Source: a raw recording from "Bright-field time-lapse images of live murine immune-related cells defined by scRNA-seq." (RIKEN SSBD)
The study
The depositors filmed single live mouse cells in bright field, isolated each with an automated cell picker and used single-cell RNA sequencing to assign its type. One set covers three cell lines (T cell, leukemia, hematopoietic progenitor); the other covers primary blood CD4+ T, CD8+ T and B cells.

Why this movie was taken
It is one of many single-cell recordings in a collection pairing label-free movies with sequencing-defined types; it was not chosen for a particular event. The cell was typed as the hematopoietic progenitor line; the lines were apparently imaged as a mixture (inferred from the file name). No treatment is recorded; medium, temperature and substrate are unknown. Single-plane greyscale transmitted light, Nikon Ti2-E, 20x objective; brightness is optical contrast and depends on focus, not a reporter. 30 frames, 1 min apart, 0 to 29 min. The field is 32 x 32 µm, enlarged 4x to 0.08 µm per pixel, with fixed contrast and no frames dropped or averaged. The crop appears re-centred on the cell in each frame (inferred), so travel across the dish cannot be read.

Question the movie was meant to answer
What do the outline, shape and internal bright-field texture of this cell look like over 29 min, and do they change?

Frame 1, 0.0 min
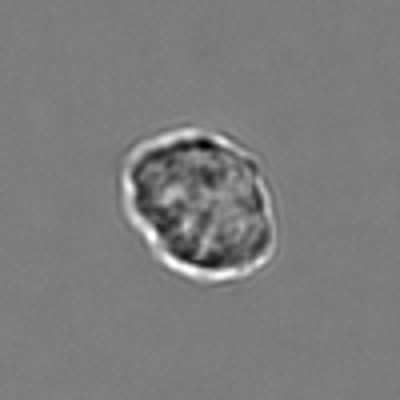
This is a single mouse hematopoietic progenitor-line cell, a blood-forming precursor that normally grows unattached or loosely attached. Progenitors of this kind typically have a large nucleus, a modest rim of cytoplasm with mitochondria and vesicles, and a thin actomyosin cortex beneath the membrane. The cortex pulls inward against the cell's internal pressure, so a relaxed suspended cell tends to round up, while local differences in actin assembly, myosin pull or membrane attachment make it bulge, ruffle or polarise. The recording asks how far outline and interior change over half an hour in a cell whose identity was then fixed by its RNA. Without a label, contrast comes from refractive index and focus, so no organelle can be named with certainty.

The cell now appears intact and is not dividing in two: its boundary is continuous, and no cleavage furrow, large bleb or fragmentation is visible. Its cell-cycle stage cannot be read, because no nuclear border or chromosome mass stands out. It is about 13 × 10 µm and oval rather than round, with a flattened flank, a blunt corner and a small notch on the opposite side, which suggests that cortical tension is uneven or that it touches the substrate weakly. Its interior is coarsely mottled, probably from organelles and nuclear structure overlapping in one plane. One frame cannot show whether this shape is stable or shifting.

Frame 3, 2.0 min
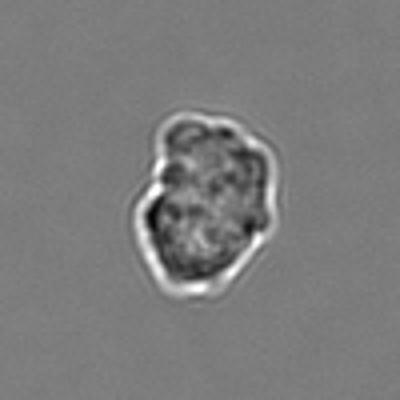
The progenitor is actively remodelling its surface, so the oval seen at the start was a passing shape. In the first minute it mainly lengthens and raises a small corner on one flank. By 2 min it is about 14 µm long, with a rounded lobe roughly 3-4 µm wide at one end, a sharp indentation in the flank below it and straighter, angular edges around the other end.

A change this large within a minute or two fits a cortex in which myosin pulls some regions inward while weaker or actin-assembling regions push out. The lobe could be a pressure-driven bleb or a broad actin-driven protrusion; one-minute sampling cannot separate them, and rolling of a loosely attached cell may add to the change. The indentation is mainly on one side, so it does not look like a cleavage furrow. The interior mottling has also rearranged, probably as organelles shift with the deforming cell, though focus or rotation could contribute. The boundary stays continuous, so nothing here indicates lysis.

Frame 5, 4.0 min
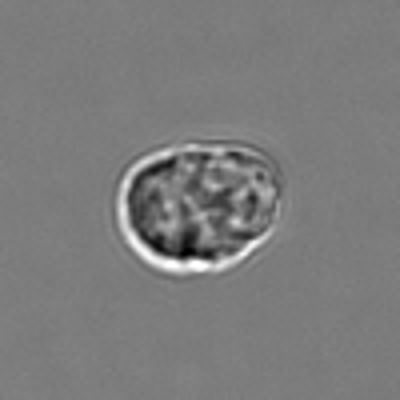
The progenitor takes back its lobe and returns to a compact oval, so its surface deformations are reversible. By 3 min the lobe and the deep flank indentation are gone, replaced by one broad, rounded cap with a small step where it meets the flank. By 4 min most corners have smoothed out and the cell measures about 13 × 10 µm, with only a shallow notch left. Blebs in other cells typically retract within a minute or two as actin and myosin reassemble under the membrane, so this timing is compatible with a bleb but does not rule out an actin-driven protrusion.

The long axis also turns by nearly a right angle between 3 and 4 min. The cell may have rolled or swivelled on a weak attachment, or contracted along one axis and extended along another. One end now has a fainter edge, perhaps because it is thinner or tilted out of focus. The smaller outline therefore does not establish volume loss, and the shallow notch gives no evidence of division.

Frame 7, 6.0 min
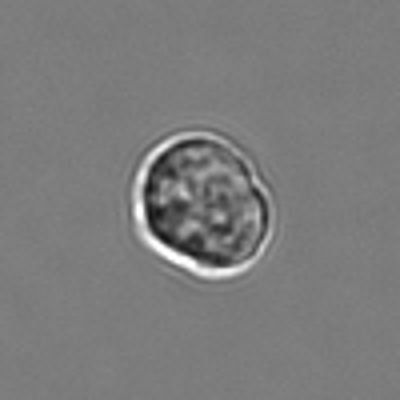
The progenitor briefly tapers, then rounds up again, so the same end of the cell seems to keep being remodelled. By 5 min the end with the faint edge has drawn into a low-contrast point, making a teardrop about 13-14 µm long. This fits a thin, actin-supported protrusion or a membrane tip held on the substrate, more than a round, pressure-driven bleb. By 6 min the point is gone and a broad, smooth cap with a crisp edge takes its place, on a body of about 12 × 10 µm. The cell probably pulled the tip back by cortical contraction or lost a weak attachment, although tilting could also hide it.

A small step marks the cap on one flank, with a shallow concavity on the other. The neck between them is still about 8 µm wide, so this looks like uneven cortical tension, perhaps with a new bulge, rather than division. The interior mottling changes again each minute, so no single structure can be followed, but the continuous boundary argues against lysis.

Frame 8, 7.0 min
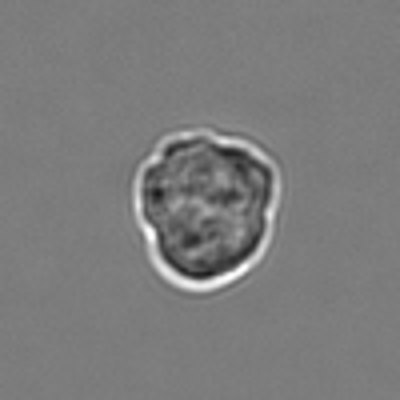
The progenitor now deforms its surface at several places at once, where earlier it mostly remodelled one end. Within a minute, the smooth oval with a single cap gains three or four low, broad bulges, each about 3-5 µm wide and separated by shallow notches. These bulges occupy one half of the outline, while the opposite end stays smooth and rounded. The cortex is probably contracting unevenly, with the notches marking stiffer or better-anchored membrane between small blebs or broad actin-rich ruffles. The 6 min cap may have been retracted or rotated out of profile.

The body widens to about 12 × 11 µm and its projected area grows by roughly 15% within the minute. A cell that flattens or pushes outward at several points would do this at constant volume, and the notches between the bulges argue against simple swelling, but height is not recorded, so a volume change cannot be excluded. Notches lie on both flanks, but the cell is still about 9 µm wide between them, too broad and irregular to call a cleavage furrow. The interior looks more evenly grey, with a few compact dark spots, probably from organelle movement, rotation or a focus shift. The unbroken edge and low bulges do not suggest apoptotic fragmentation.

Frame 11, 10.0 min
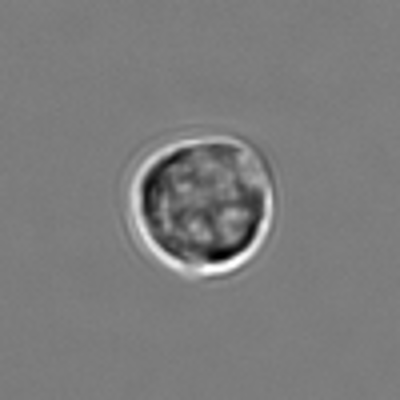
The progenitor takes back its scattered bulges within a minute and moves toward its roundest shape so far, which supports the view that these deformations are local and reversible. At 8 min it is a smoother oval with a blunt corner at one end, but the flank near the opposite end carries a stretch about 3-4 µm long where the edge is faint and the interior beneath it pale and finely speckled. This patch is gone at 9 min, when a crisp rim runs all round and straight facets meet at several corners. By 10 min the cell is nearly circular, about 11 µm across. Cortical tension has probably evened out, or a weak attachment has let go, allowing internal pressure to round the cell. Its smaller outline could mean that it is taller, so volume loss is not established.

The cell is still not uniform. At 10 min a second pale, organelle-poor patch, about 4 µm long, lies under a faint-edged stretch of membrane on another part of the rim, and a tiny nub sits far from it. Each patch could be a shallow bleb filled with clear cytosol, or a thin or tilted margin; that they come and go within a minute fits either. The interior now shows coarser pale areas, possibly vesicles or nuclear regions, though rotation or focus could reveal them. Rounding alone does not indicate mitosis, and no furrow is visible.

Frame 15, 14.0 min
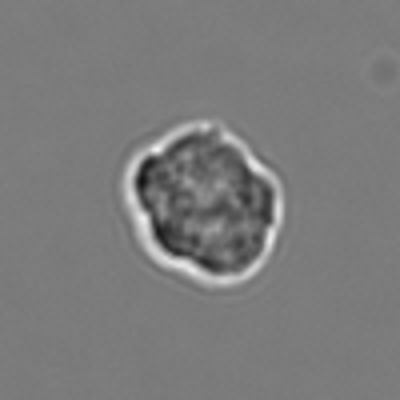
The progenitor leaves its rounded state and deforms all around its rim, so the rounding was a brief pause. By 11 min the pale patch is gone and a nub about 2 µm wide sits on roughly the same flank. It could be the remnant of a shallow bleb or a new small one, though rotation prevents a firm link. By 12 min the nub is gone and a single cap about 3-4 µm wide rises from a nearly round body. The faster change comes next: at 13 min a step and notch indent one flank, and by 14 min several low lobes ring the cell.

The cortex is probably alternating between even tension and patchy contraction. The outline lengthens from about 11 to 13 µm, most of the added area coming between 12 and 13 min, but simple swelling should smooth the membrane, so the notched rim better fits a cell flattening or pushing outward in places; focus may add to the apparent size. From 13 to 14 min the interior keeps much of its pattern and orientation, including a dark streak about 3 µm long near the middle that fades, so these lobes probably come from reshaping of the surface more than from rolling. The notches remain shallow and scattered, unlike a furrow, and no fragments separate.

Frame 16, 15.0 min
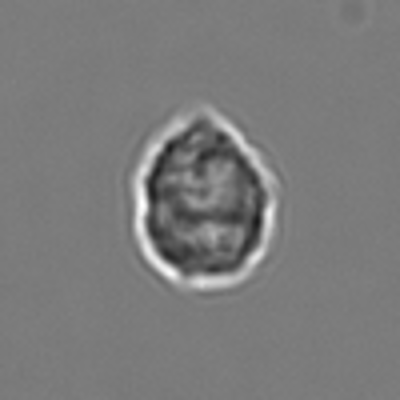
The progenitor gathers its scattered lobes into one polarised shape, a teardrop about 14 × 11 µm with a blunt tip opposite a broad, rounded end. Most notches flatten within the minute as the cell narrows and lengthens, so cortical contraction along the flanks probably pushes cytoplasm toward the tip while actin assembly or a weak attachment holds it out. The tip forms near the faint, nicked stretch of rim seen at 14 min, which may have been a weaker patch of cortex. The interior keeps much of its pattern while the outline changes, so the teardrop is a real change of shape more than a rolled view. Its soft edge resembles the 5 min taper, so the cell can return to this shape, but one frame does not show sustained polarity or migration.

Inside, the central streak seen at 13 min and fainter at 14 min is now a dark band about 5-6 µm long bordering a paler area. Its presence in three successive frames makes it more than a moment's overlap: it could be a nuclear margin or fold, or aligned organelles. It lengthens as the cell tapers instead of rounding, so it is not evidence of a mitotic plate.

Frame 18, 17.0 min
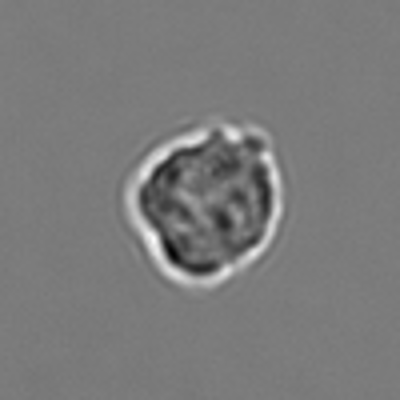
The progenitor gives up its teardrop within a minute, so the polarity at 15 min was transient and gives no sign of sustained migration. By 16 min the tip has become a blunt cap about 5-6 µm wide on an oval still about 14 × 11 µm, with a step on one flank and a faint gap in the rim. The interior pattern largely holds its place over that minute, so the tip was probably remodelled, its cytoplasm spreading as the cortex there widened or an attachment let go, and not simply turned out of profile. By 17 min the cell has shortened to about 13 × 11 µm, with angular flanks and a broad bulge at the opposite end, and its long axis has turned by roughly 30 degrees.

A nub about 2 µm wide now sits near the former tip, beside a small nick. It could be a small bleb where cortex is weak, or a folded remnant of the cap; the turn prevents a firm link. It remains joined to the body, so it is not a shed fragment.

The dark internal band is still recognisable in place at 16 min, though shorter and uneven, and is lost among separate spots and slanting streaks at 17 min. Outlasting several changes of outline, it fits a nuclear fold or clustered organelles better than a mitotic plate, although rotation or focus could explain its loss.

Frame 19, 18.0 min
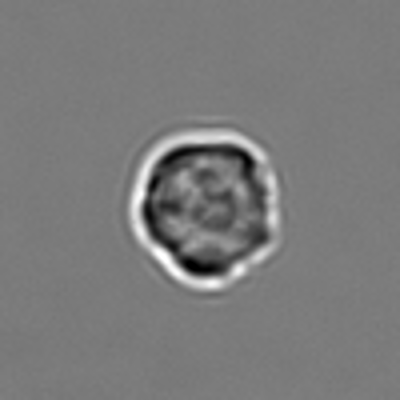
The progenitor takes back the small nub and smooths the end that carried it, while the broad bulge opposite persists. That the nub is gone within a minute fits a small bleb being retracted, or a fold flattening as cortical tension recovers, although rotation could hide it. The bulge, about 4-5 µm wide, now stands out more because the flanks beside it draw in, probably where the cortex contracts harder. The cell measures about 12 × 11 µm, a little shorter than a minute earlier with almost the same projected area, so it redistributes its contents without clear volume change, and the notches are too shallow for a furrow.

The irregular rim now lies along one flank, a straight stretch about 5-6 µm long with a faint, beaded edge between a step and a corner. This could be a low, ruffling margin, or the former tip region turned sideways. A roughly 3 µm ring-like feature appears near the centre, possibly a vesicle or nuclear structure; the darker inner rim suggests focus or height also changed.

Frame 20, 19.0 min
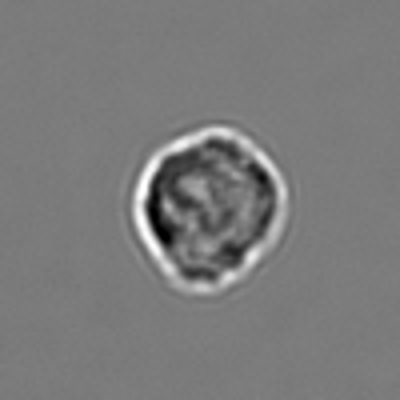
The progenitor smooths its ruffled flank and raises a blunt corner on the previously smooth end, so the site of remodelling shifts around the rim within a minute. The straight, beaded edge and its step give way to a continuous, outwardly curved margin. The cortex there has probably been rebuilt evenly, or cytoplasm has filled a slack patch of membrane; rotation could also turn the ruffles out of view. At the new corner, one adjoining flank flattens and dips slightly, which fits local contraction beside a weak outward push.

The opposite bulge persists for a third frame but is lower, with only shallow notches beside it, so it may be retracting. The cell is about 12.5 × 11 µm, giving no evidence of volume change or a furrow.

The ring-like feature is no longer recognisable; a pale patch with a curved dark border lies nearby. That weakens the idea of a stable vesicle and fits overlapping organelles or nuclear folds that shift, although focus may contribute, since the dark inner rim is also patchier.

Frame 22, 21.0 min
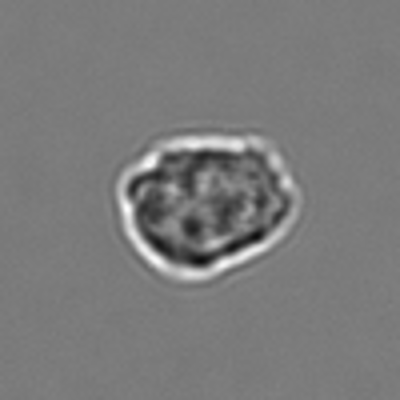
The progenitor breaks out in small surface protrusions, then flattens into an elongated oval, so its cortex shifts from local weakness to contraction across a broader region. By 20 min a nub about 1.5 µm wide rises near the blunt corner of a minute earlier, and a low, pale bulge about 5 µm wide lifts from the neighbouring flank. The interior keeps its pattern over that minute, including the pale patch and its dark border, so these protrusions are new and were not rolled into view. The bulge has a faint, beaded edge and few visible organelles beneath it, which fits shallow blebs filling with cytosol, although a ruffled margin could look similar.

By 21 min the nub is gone and a straight margin about 6-7 µm long runs along that side; the beaded stretch persists at one end. The cell is now about 14 × 10.5 µm, with its long axis turned by roughly 40-65 degrees. Contraction across one axis probably pushes cytoplasm into both ends, including a rounded lobe behind a step. Here the interior pattern is lost, so rolling could contribute. The shallow indentations do not form a furrow. The mottling now holds a dark spot about 1.5 µm wide that cannot be identified.

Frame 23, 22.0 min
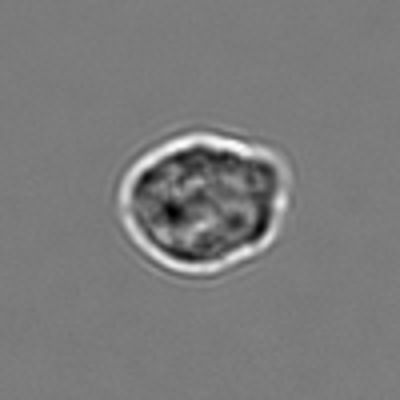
The progenitor evens out one end while the other keeps remodelling, so its cortical unevenness is now concentrated at a single end. Within a minute, the rounded lobe and its step merge into a smooth, broad curve, probably as cortical tension equalises there and the lobe's cytoplasm flows back. The long straight margin bends outward to a blunt peak, so the contraction that flattened it has probably relaxed.

At the opposite end, the beaded stretch gives way to a low, rounded cap about 4-5 µm wide, with a faint, smoother edge between a step and a small nick. This fits cytosol filling a slack patch of membrane as a shallow bleb, though a ruffle tilting or rotating could look similar. The cell shortens to about 13 × 11 µm, without clear volume loss or a furrow.

Two compact dark spots now stand out inside; either could be the 21 min spot, so its movement cannot be traced.

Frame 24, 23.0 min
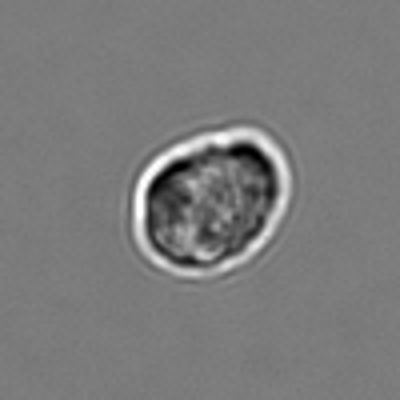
The progenitor absorbs its shallow cap into a broad, rounded end, so the unevenness that was concentrated there at 22 min largely disappears within a minute. The faint edge and nick give way to a continuous, crisp margin, probably because actin and myosin have rebuilt the cortex under the slack membrane, although rolling could have turned the cap out of profile. The long axis has also tilted by roughly 20-30 degrees, which fits either a swivel on a weak attachment or cytoplasm pushed into a new corner.

The blunt peak is no longer recognisable. One flank is now nearly straight, with a slight dip where it meets the rounded end, probably a remaining site of local contraction. The cell stays about 13 × 10 µm, without clear volume change or a furrow.

Both compact dark spots are lost in a finer mottling, so neither behaves as a stable landmark. Dark crescents now line parts of the rim, so a change in focus or cell height may contribute.

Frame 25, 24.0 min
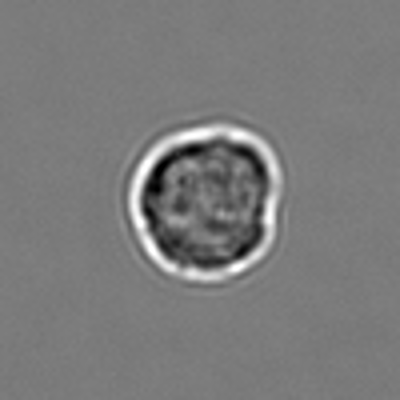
The progenitor rounds up again but pulls in one flank, so its cortical tension is more even around most of the cell and stays uneven at one site. Within a minute, the 13 × 10 µm oval becomes a nearly round body about 12 × 11 µm. The straight flank and its dip bow outward into a smooth curve, probably as local contraction there relaxes and cytoplasm flows back beneath it.

On the adjoining side, a shallow notch under 1 µm deep now separates two broad, rounded shoulders, and the rim is fainter beside it. This fits a patch of cortex contracting, or a weak attachment holding the membrane, while its neighbours bulge. Part of the interior pattern, including a small bright streak above a dark spot, keeps its place while the outline changes, which makes rolling an existing fold into view less likely. The notch has no partner opposite, so it is not a furrow.

The interior becomes more evenly grey, with a few blurred dark spots inside a more continuous dark rim. Organelles may have redistributed, but a change in cell height or focus could produce the same look, so neither volume change nor mitotic rounding is established.

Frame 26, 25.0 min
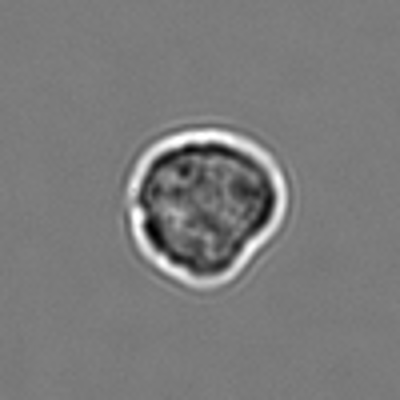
The progenitor loses its rounded form within a minute and draws into a broad dome tapering to one blunt lobe, so the 24 min rounding was another brief pause. The sharp notch gives way to a wider, shallow indentation about 4 µm long that runs into the lobe. Contraction has probably spread along that flank, pushing cytoplasm into the lobe and the opposite shoulder. The cell still measures about 12 × 11 µm, without clear volume change or a furrow.

Some of this may be a swivel. Two dark spots on one side, a small irregularity in the nearby rim and the indentation all sit further round in the same direction, the spots and the rest of the interior pattern by roughly 20 degrees. The indentation shifts more, so turning alone is unlikely to explain the new shape.

The rim irregularity is now a faint gap beside a small step, probably a fold or a weakly supported patch of membrane. Nothing bulges or leaks there, so it does not indicate rupture.

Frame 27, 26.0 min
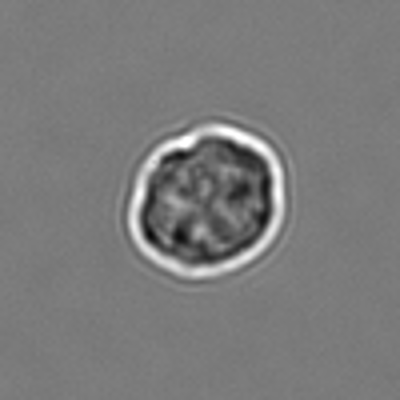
The progenitor takes back its blunt lobe within a minute and raises a low cap on the opposite side, so active remodelling shifts across the cell instead of building on one end. The long indentation beside the lobe fills out into a smooth, gently convex flank, probably as contraction there relaxes and cytoplasm flows back. The body becomes a slightly angular, rounded oval about 12 × 11 µm, without clear volume change.

The new cap is about 4-5 µm wide, set off by a sharp step on one side. Its edge is crisp, but the interior beneath it is smoother and paler, which fits clear cytosol entering a shallow bleb where the cortex is weak, though a broad ruffle could look similar. The step has no deep partner opposite, so it is not a furrow.

The faint rim gap has closed and a small beaded stretch lies further round, perhaps the same fold turned. One dark patch stays roughly in place while others disappear or emerge, so simple rotation is unlikely to explain everything.

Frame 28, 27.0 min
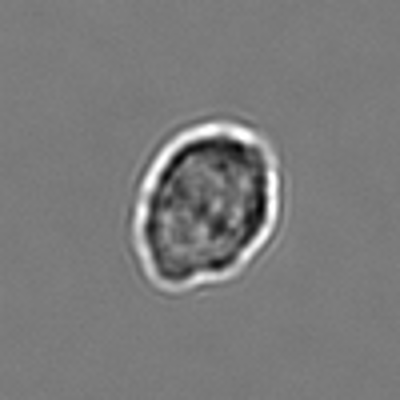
The progenitor takes back the low cap and pushes out a blunt lobe at nearly the opposite end, changing within a minute from an angular round to an oval about 14 × 11 µm. Where the cap and its sharp step stood, the margin is now smooth and crisp and the paler zone beneath has given way to a dark inner rim. This fits a shallow bleb whose cortex has been rebuilt, though rolling could have carried it out of profile.

The new lobe, about 3-4 µm wide, sits beside a shallow one-sided indentation. Contraction across the narrowed body probably drives cytoplasm into it; actin assembly there could contribute. Neither flank forms a furrow, and the narrower but longer outline gives no clear evidence of volume loss.

A short, faint-edged stretch behind a small step lies near the other end, perhaps another slack patch of membrane. The two dark patches are no longer recognisable amid finer mottling, so they do not serve as landmarks.

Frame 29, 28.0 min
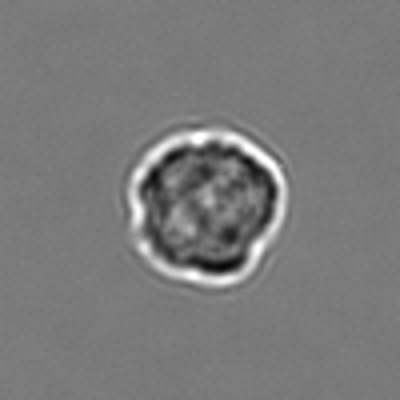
The progenitor gives up its elongated form within a minute and becomes a compact, scalloped round about 12 × 11.5 µm, so contraction that had narrowed the whole body now seems to act at several separate points on the rim. The narrow lobe gives way to a broader one, about 5 µm wide and roughly 45 degrees further round the cell, set off by a clear notch on one side and a shallow dip on the other. Cytoplasm may have spread the old lobe sideways, or a new one formed beside it. A swivel that large should also carry the interior round, but a dark spot nearby shifts by only about 1 µm, which argues weakly against simple turning if it is the same spot.

The faint-edged stretch near the opposite end has smoothed into a crisp margin, while a shallow indentation and a faint rim gap now mark another flank, probably a fold or slack membrane. About 9-10 µm of cell separates the main notches, so they do not form a furrow. The shorter, wider outline gives no clear sign of volume change.

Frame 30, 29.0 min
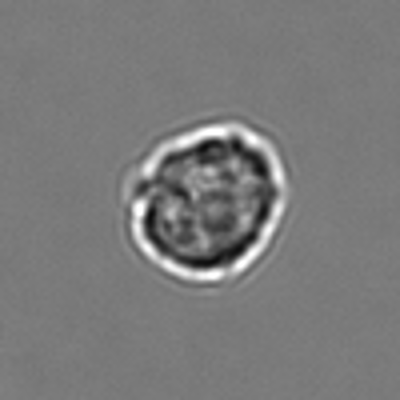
The progenitor absorbs its broad lobe and evens out most of its rim, while a small patch of one flank stays slack, so it ends the recording still remodelling. The notch and dip beside the lobe fill into a smooth curve within the minute, probably as contraction there relaxes and cytoplasm flows back. The body is now a rounded oval about 12.5 × 11 µm with a blunt corner.

Near the earlier indentation and faint gap, the crisp rim is interrupted for about 3 µm and a low, faint bulge sits just outside. A dark spot lies in the gap and a short dark streak runs inward. This fits a small bleb or thin ruffle over a membrane fold, though tilt could weaken the edge; no spilled material suggests rupture.

A rounded, dark-bordered feature about 3-4 µm wide could be nuclear structure or overlapping organelles. Over 29 min, outline and texture change repeatedly, without division, death, sustained polarity or clear volume change; the projected area ends close to where it began.

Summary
This cell, from a mouse hematopoietic progenitor line, behaves like a weakly attached cell whose actomyosin cortex pulls unevenly against internal pressure. Where the cortex tightens, the surface probably indents. Where it weakens, detaches or assembles actin, the surface bulges, and most deformations disappear within one to three minutes. The cell starts as a notched oval (0 min), raises and withdraws a lobe (2-4 min), tapers briefly (5 min), and gains several low bulges (7 min) before becoming nearly circular (10 min). It deforms again, draws into a teardrop at 15 min and loses it by 16 min. Small nubs, caps and straightened flanks then appear around the rim (17-23 min). A second, notched rounding at 24 min gives way to lobes and caps until 29 min, when one slack patch remains. The force-generating molecules are inferred, since nothing is labelled. The cell remains in one piece, with no furrow, fragmentation or sustained front.

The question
The outline and shape change repeatedly; the movie answers this part clearly. The cell is a notched oval of about 13 × 10 µm at 0 min, nearly circular and about 11 µm across at 10 min, angular at 19 min, round with a single notch at 24 min, and an oval with an interrupted rim at 29 min. The 5 and 15 min teardrops show the strongest tapering. Turning in the plane does not account for this: successive outlines still differ after the best rotation.

The texture answer is partial. The interior stays coarsely mottled, and over most minutes its spots and pale areas rearrange beyond recognition. It partly keeps its pattern at 2-3, 13-16, 19-20 and 23-25 min, with a dark central band recognisable from 13 to 16 min, so in those intervals the surface reshapes without much rolling. No structure lasts longer and no nuclear border is seen, although a T-line cell filmed the same way keeps a rounded inclusion in view for over 20 min. The bright rim also strengthens after about 17 min, so focus or cell height probably drifts. Elsewhere organelle movement, rolling and focus cannot be separated. A leukemia cell compared over the same time changed its outline about as much per minute and the T-line cell less, but single cells cannot show whether lines differ.

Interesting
1. Weak-looking patches recur along the rim: pale with a faint edge at 8, 10 and 20 min, faint-edged at 22 and 29 min, and pale under a crisp edge at 26 min. They could be shallow blebs over weakened cortex, or thin ruffles. I am fairly sure they recur, but unsure of their nature or whether they are all one thing. Blebs in T cells lacking Arp3 grow in about 19 s and retract in about 32 s [PMC7028084], so whole bleb cycles could fall between these frames. Imaging membrane and F-actin every 1-2 s would help: early blebs should lack cortical actin, ruffles should contain it. Myosin inhibition should suppress blebs; Arp2/3 inhibition should remove ruffles but may increase blebbing, as losing Arp3 does in T cells.

2. The teardrop forms at 5 and 15 min but never lasts. At 15 min the interior keeps its pattern, so the shape is real and not a rolled view. The cell may attempt polarity without stabilising it, or a weak attachment may hold a tip. Confidence is low with two events. Uncropped tracking, adhesion imaging, and comparison of fibronectin with a non-adhesive surface could decide.

3. The projected outline is about 102-111 µm² over 0-3 min, falls to about 90-95 µm² from 4 to 12 min apart from a jump to 105 at 7 min, and returns to about 100-111 µm² from 13 min on. Changing height at constant volume is the likelier explanation, but volume change is possible; confidence is low to moderate. Three-dimensional imaging or fluorescence-exclusion volume measurement would test it.

